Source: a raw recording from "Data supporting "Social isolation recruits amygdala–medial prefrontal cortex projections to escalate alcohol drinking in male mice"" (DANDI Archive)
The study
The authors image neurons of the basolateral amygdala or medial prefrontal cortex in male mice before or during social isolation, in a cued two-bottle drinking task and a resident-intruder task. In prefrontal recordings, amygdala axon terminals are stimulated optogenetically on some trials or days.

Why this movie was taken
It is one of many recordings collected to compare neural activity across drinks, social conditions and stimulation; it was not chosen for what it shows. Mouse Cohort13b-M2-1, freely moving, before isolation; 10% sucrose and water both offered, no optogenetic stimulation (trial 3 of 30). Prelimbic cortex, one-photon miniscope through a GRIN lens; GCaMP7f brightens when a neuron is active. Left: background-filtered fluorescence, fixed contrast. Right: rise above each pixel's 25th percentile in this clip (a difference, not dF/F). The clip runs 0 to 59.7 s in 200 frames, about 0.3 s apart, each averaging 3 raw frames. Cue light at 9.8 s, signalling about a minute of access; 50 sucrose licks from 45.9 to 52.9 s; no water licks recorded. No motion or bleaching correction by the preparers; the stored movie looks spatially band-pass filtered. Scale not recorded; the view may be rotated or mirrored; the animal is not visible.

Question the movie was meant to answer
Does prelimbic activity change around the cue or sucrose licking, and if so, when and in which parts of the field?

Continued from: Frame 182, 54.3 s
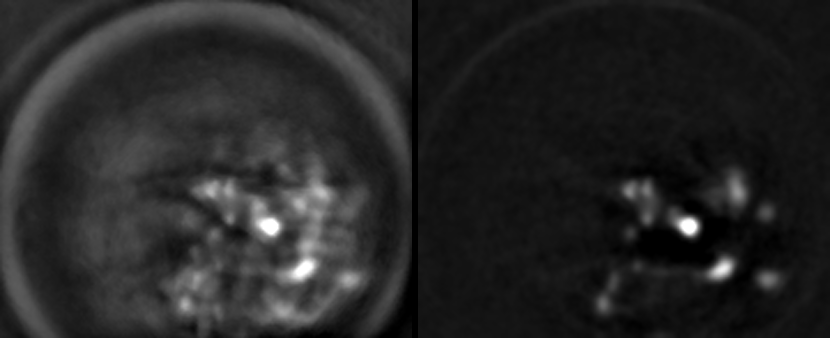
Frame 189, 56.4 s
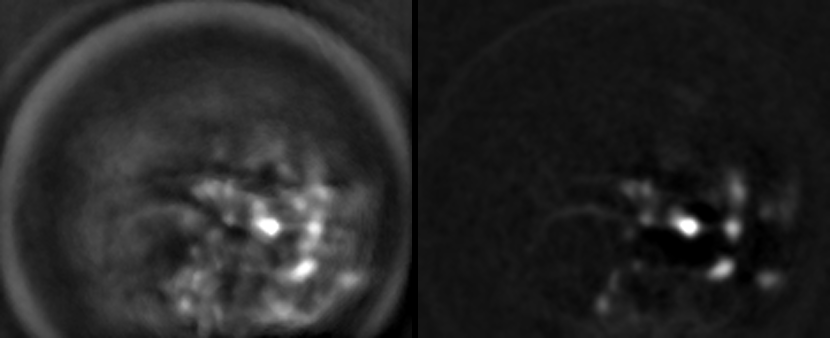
A new prelimbic neuron comes on after drinking while most of the bout-related ensemble runs down. This cell, between the dominant neuron and the cluster's outer edge, is barely detectable at 54.9 s and climbs steadily through 56.4 s, implying repeated spikes. Because it starts about 2 s after the last lick, it is a better candidate than the tapering body for a post-consumption signal, such as leaving the spout or evaluating the outcome, but similar lone onsets occurred before drinking. Vessel-side streaks strengthen over the same period, so tissue shift may contribute; its compact, fixed outline favours firing.

The tapering body peaks around 54.3 to 54.6 s and then dims slowly, so its drive is weakening. The pair above the vessel, the lower-group neuron and the upper-cluster site also fade gradually, and the small neuron above the outer-edge patch nearly disappears. The dominant neuron remains at the display ceiling 3.5 s after licking, longer than sensor decay after a brief burst would usually last, so it is probably still firing without lick movement. A lobe on its flank facing the vessel brightens from about 55 s and makes the cell look elongated; it could be a process of that cell or an overlapping neighbour becoming active.

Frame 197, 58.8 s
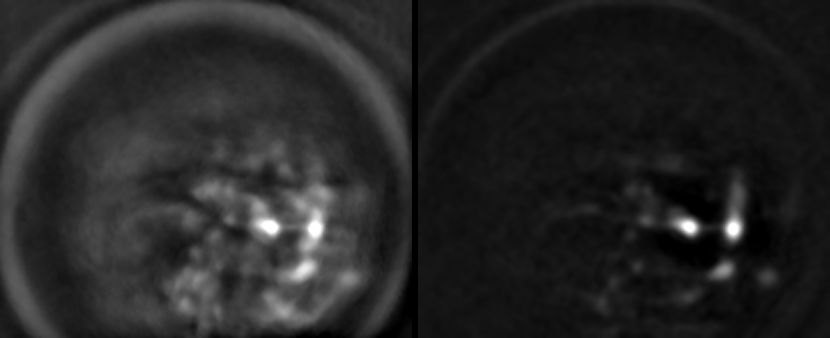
The prelimbic neuron recruited after drinking now becomes one of the two strongest cells, while most of the bout ensemble keeps running down. It brightens from frame to frame, reaching the display ceiling by about 58.5 s, nearly 6 s after the last lick. About 4 s of rising calcium implies sustained firing, supporting a role after consumption, such as leaving the spout or outcome evaluation, though one trial cannot exclude chance.

The upper-cluster site now joins this soma as a straight, tapering band. The stretch nearest the soma brightens with it, as an apical dendrite filling during firing would, but the original upper site keeps dimming on its own course. Two overlapping sources, this cell's dendrite and a separate neuron active during licking, are therefore likelier than one pyramidal cell.

The dominant neuron's saturated area falls to about half its size at 56.4 s, suggesting its firing is slowing clearly. The tapering body, outer-edge patch and vessel pair dim, and the lower-group neuron is almost gone. The lens rim and streaks return at 58.8 s, so the faint new signals low in the cluster may reflect displacement.

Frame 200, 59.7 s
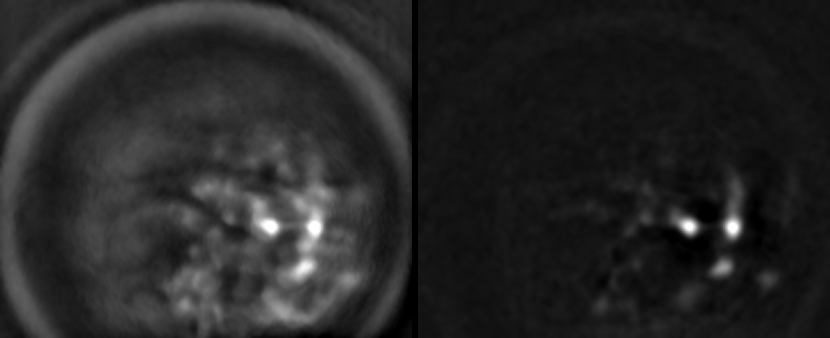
The prelimbic ensemble ends the clip still partly active, with two neurons holding strong calcium signals nearly 7 s after the last lick. The neuron recruited after drinking stays at the display ceiling but no longer visibly grows, so its climb has probably levelled off. The dominant bout neuron's saturated area more than halves again within a second, so its calcium is now falling steadily. The band joined to the post-drinking soma keeps its shape as the lens rim fades, which favours a real dendrite with an overlapping second cell over displacement.

The vessel pair sinks nearly to background, and the tapering body and outer-edge patch linger weakly. One faint signal low in the cluster outlasts the rim, so displacement alone may not explain it.

Across this trial, the cue brought no clear population response, whereas licking accompanied staggered, sustained recruitment within the labelled cluster that peaked as drinking ended and outlasted it. One bout cannot establish tuning.

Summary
Prelimbic neurons fire in sparse, shifting subsets; each burst of spikes admits calcium, brightens GCaMP7f and fades as calcium is cleared. From 0 to 45 s, a few cells were active at a time, mostly in sequence and several of them repeatedly, with small joint episodes near 12.6 and 18 s. The cue at 9.8 s brought no field-wide change. An outer-edge neuron rose from 44.7 s and peaked before the first lick, and one below the main vessel began at about 45.3 s. During licking (45.9 to 52.9 s), recruitment was staggered: a lower-group neuron peaked early and faded, a mid-cluster neuron climbed from about 46.2 s to the display ceiling, and others joined up to the last licks. The area of raised signal grew at least sixfold, peaked at 53.1 s and then halved by the end. The mid-cluster neuron stayed bright, though shrinking, to 59.7 s, and another neuron switched on at about 55 s and reached the ceiling by 58.5 s. Tissue or focus shifts explain some thin streaks and edge signals.

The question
The movie answers this partly. Activity did change around licking, within the labelled cluster and the lower group beside it: 36.3 s shows few active cells, 53.1 s shows the most, about four times the area of the largest earlier episode, and 59.7 s shows two strong cells persisting. The steps from 44.7 to 47.4 s show that two neurons began before licking while others came on after it started. Most late recruits turned down together as licking stopped. Around the cue, only individual cells changed; the clearest, above the vessel, was already brightening at 9.6 s, so no cue response is demonstrated. In rats, about 30% of medial prefrontal neurons change firing around lick bouts, more at onset than offset (PMC3622888), so the link to drinking is plausible. But one bout, unseen behaviour and no water licks leave taste, movement, reward and chance unseparated, and in a comparable clip from another mouse active area was only slightly larger during licking than outside it. The dim remainder of the field may be poorly labelled or out of focus, so its silence is uninformative.

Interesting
First, the strongest bout cells, mid-cluster, lower-group and below the vessel, were almost silent for the preceding 45 s, whereas cells that fired repeatedly before, such as the one across the vessel (12.6 and 33.3 s), took little part. Drinking may draw on a separate subset. I am confident of the contrast in this clip, but not of its generality; cross-bout tracking of the same cells, including water bouts, would test it.

Second, the dominant mid-cluster neuron outlasts the final lick by nearly 7 s. Its saturated area stops growing late in the bout and falls by most of its size by the end, so it may hold a waning reward or satiety signal, or simply clear calcium slowly. Comparing its decay after spontaneous events, water bouts and interrupted sucrose bouts would separate these.

Third, two places that look like single cells probably hold two. Low in the cluster, the tapering body of the late bout is centred about half a soma from the neuron active at 18.3 and 36.3 s. In the upper cluster, the band's far end dims while its near end brightens with the post-drinking soma. I am moderately confident; source extraction or two-photon imaging of the same sites would settle identity before any tuning is claimed.

